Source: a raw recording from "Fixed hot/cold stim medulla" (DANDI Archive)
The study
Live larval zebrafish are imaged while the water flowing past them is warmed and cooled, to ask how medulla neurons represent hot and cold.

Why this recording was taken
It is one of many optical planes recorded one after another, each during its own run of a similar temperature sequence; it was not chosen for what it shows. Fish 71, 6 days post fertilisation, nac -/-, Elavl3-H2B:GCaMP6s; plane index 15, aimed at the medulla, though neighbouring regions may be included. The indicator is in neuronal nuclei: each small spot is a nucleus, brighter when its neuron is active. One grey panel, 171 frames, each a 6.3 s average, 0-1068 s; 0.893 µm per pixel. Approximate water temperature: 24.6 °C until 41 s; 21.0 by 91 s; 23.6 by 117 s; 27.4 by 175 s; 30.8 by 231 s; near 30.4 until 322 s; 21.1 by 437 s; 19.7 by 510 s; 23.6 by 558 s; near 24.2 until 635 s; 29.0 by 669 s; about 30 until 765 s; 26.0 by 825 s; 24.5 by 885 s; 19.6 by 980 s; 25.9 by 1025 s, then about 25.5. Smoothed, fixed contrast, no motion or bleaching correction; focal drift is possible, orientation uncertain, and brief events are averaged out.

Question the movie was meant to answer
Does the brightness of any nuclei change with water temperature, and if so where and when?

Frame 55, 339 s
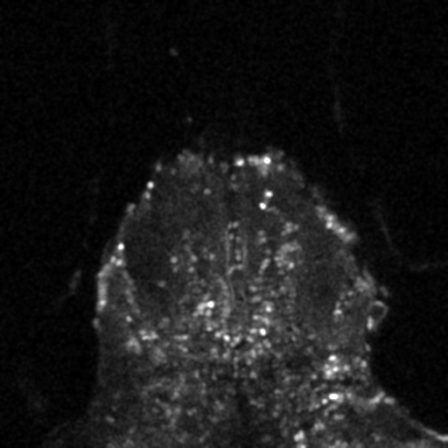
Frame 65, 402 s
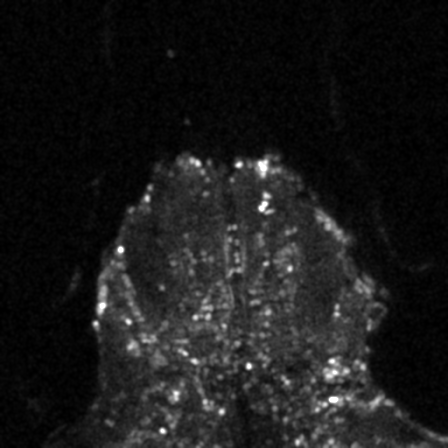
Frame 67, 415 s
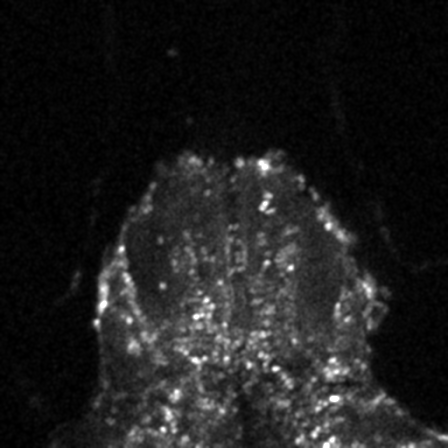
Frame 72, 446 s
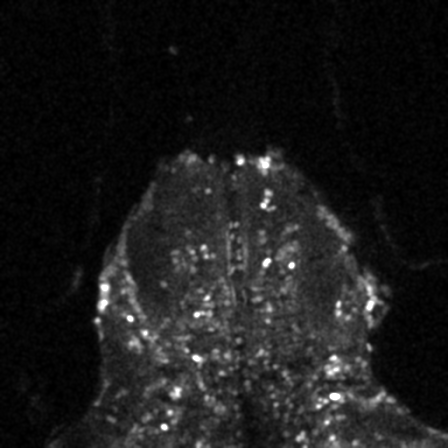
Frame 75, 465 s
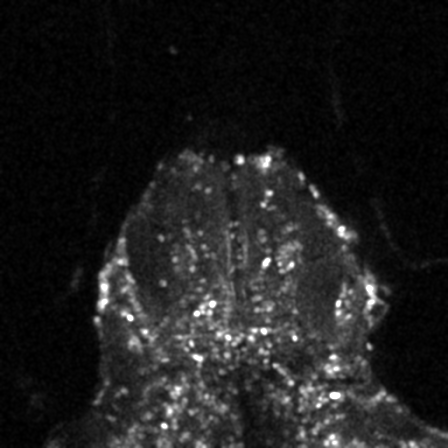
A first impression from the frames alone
The 'cold' pair also brightens on both hot plateaus, suggesting a U-shaped response to thermal extremes. Seen: the pair is strong in all three coolings (about 75-107, 421-528 and 911-980 s). Nuclei at the same two places are also moderately bright at 270-302 s and 748-760 s, near 30 °C, with the compartment walls in similar form. They are weaker as heat is withdrawn (333-364 and 792-854 s) and low at 19-25 s. The notes mentioned hot-water brightness only for the nucleus beside the compartment. Inference: the cells may signal distance from a preferred temperature, converging hot and cold input, rather than cold. Alternative: each spot is two overlapping cells, one for cold and one for heat. The medial spot looks round at 88 s but elongated at 270 s and 949-980 s, which keeps this possibility open.

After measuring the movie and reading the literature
Tissue movement clouds an apparent hot-and-cold brain cell
Two spots in one young zebrafish's hindbrain brighten in cold water and, more weakly, in part of both hot spells, but one spot is several touching nuclei and the tissue shifts whenever the water temperature changes, so this recording cannot show that any single cell responds to both heat and cold.

The test this claim needs, the same nuclei at the same depth in hot and neutral water, cannot be run here: hot frames have no close neutral match. The cause of the hot brightness therefore stays untested.

What is seen: in one fish and one plane, two spots are strong in three of three coolings and moderately bright in part of two of two hot plateaus. In steady water, within one depth state, M1 is 0.51 in heat (8 frames) and 0.39 at neutral temperature (13 frames); E is 0.41 and 0.26. All 8 hot frames exceed the neutral mean for both spots, but only 1 (M1) and 4 (E) exceed it by two standard deviations. The first reader's observation is confirmed.

Three facts weaken a U-shaped reading.

First, M1 does not simply follow temperature. It is 0.28-0.30 while water is still about 30 °C, and 0.53 at 24.2 °C after a cold period; leftover cold activity may add to the second value.

Second, the tissue moves with the stimulus. Image shift follows the rate of temperature change in 4 of 4 movies of this fish, and so does the depth in view. Much of each hot period shows another depth. This makes a focus effect possible; it does not prove one. M1 declines after 4 of 6 returns to this depth, but in the first hot plateau it peaks at the eighth frame.

Third, the medial spot is a rod of at least two nuclei. Its lower part stays bright while M1 fades and is nearly dark in some neutral blocks. That explains the elongated shape, but not E, which shows no visible doublet in heat.

Evidence the other way is kept. Against the most similar neutral frames both spots retain an excess in both plateaus, while a neighbouring nucleus does not. E passes all five periods in a depth-restricted screen; M1 fails one. Spots passing both hot and cold criteria are nevertheless close to chance: 4 against 2.7 expected here, and 4, 1 and 4 against 4.6, 4.1 and 6.4 in three other planes.

Processing matters. Each frame averages 15 raw frames with 1.3-pixel smoothing and no motion correction, from a single plane. This can merge nuclei about 5 µm apart and blend depths; clipping flattens cold peaks. It could have produced the rod's mixed signal.

Cells excited by both heating and cooling are known in flies and, as cited there, mammals; axial-motion artefacts are known. No source paper was found. My best explanation is depth change plus mixed nuclei, about 58%; a true hot-and-cold cell, most plausibly E, about 20%. The secure result is the caution: in this fish's files, movement is locked to heating and cooling rate.

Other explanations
1. A genuine single cell excited by both cold and heat (about 22%). For: the excess in both plateaus, best in E; with the depth-restricted screen E passes all 5 periods (z 1.05, 2.03, 3.03, 3.65, 4.4). Against: M1 passes 4 of 5 (second hot z 0.44) and is 0.28-0.30 at 30 °C but 0.53 at 24.2 °C. Spots passing both criteria are near chance (4 v 2.7).
2. Separate neighbouring hot and cold nuclei, with no depth effect (about 14%). For: M2/tail dissociate from M1; a hot-only nucleus lies at (273,292). Against: M1's own position and E brighten with no visible second nucleus at E.
3. Spontaneous or arousal-linked events (about 6%). For: M1, M2 and E peak together at 301 s. Against: brightening in both plateaus.
Clipping does not create the hot signal (E about 0 clipped pixels in heat; my medial clipping count there used a faulty mask and is not used). Bleaching is unlikely: neutral M1 shows no steady decline, 0.29, 0.42, 0.23, 0.32 in time order.

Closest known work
PMC10624821 (passages opened): Drosophila TPN-III second-order neurons give ON responses to heating or cooling and track rate of change; it also cites mammalian cells responding to both. Same: hot and cold converge in one cell. Different: insect, onset responses. If the cell were real, only its place (larval fish hindbrain) and its plateau response would be new.
PMC7318612 (passages opened): axial-motion artefacts in single-plane imaging and a correction. Same: kind of artefact. Different: behaviour-linked motion in mice. New here: in these files motion follows heating and cooling rate.
PMC9831669, PMC8208100 (abstracts in searches only): mouse dorsal-horn cold and projection neurons; not a U-shape test.

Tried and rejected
- Depth matching by landmark correlation: leaves an excess, but similarity of about 0.83 is the same for hot and neutral pairs, so small depth differences may be missed.
- Depth matching by principal components: no close neutral neighbours; component 2 correlates -0.83 with temperature and may include activity.
- Peak after every depth return: mixed, 4 of 6 runs, confounded by preceding cold or following cooling; downgraded from my first draft.
- NMF of the medial patch: depends on component number; fixed Gaussians used instead.
- First population screen: failed to recover the pair, so replaced by the depth-restricted one, which recovers E but not M1.
- Medial clipping count: mask error, discarded.

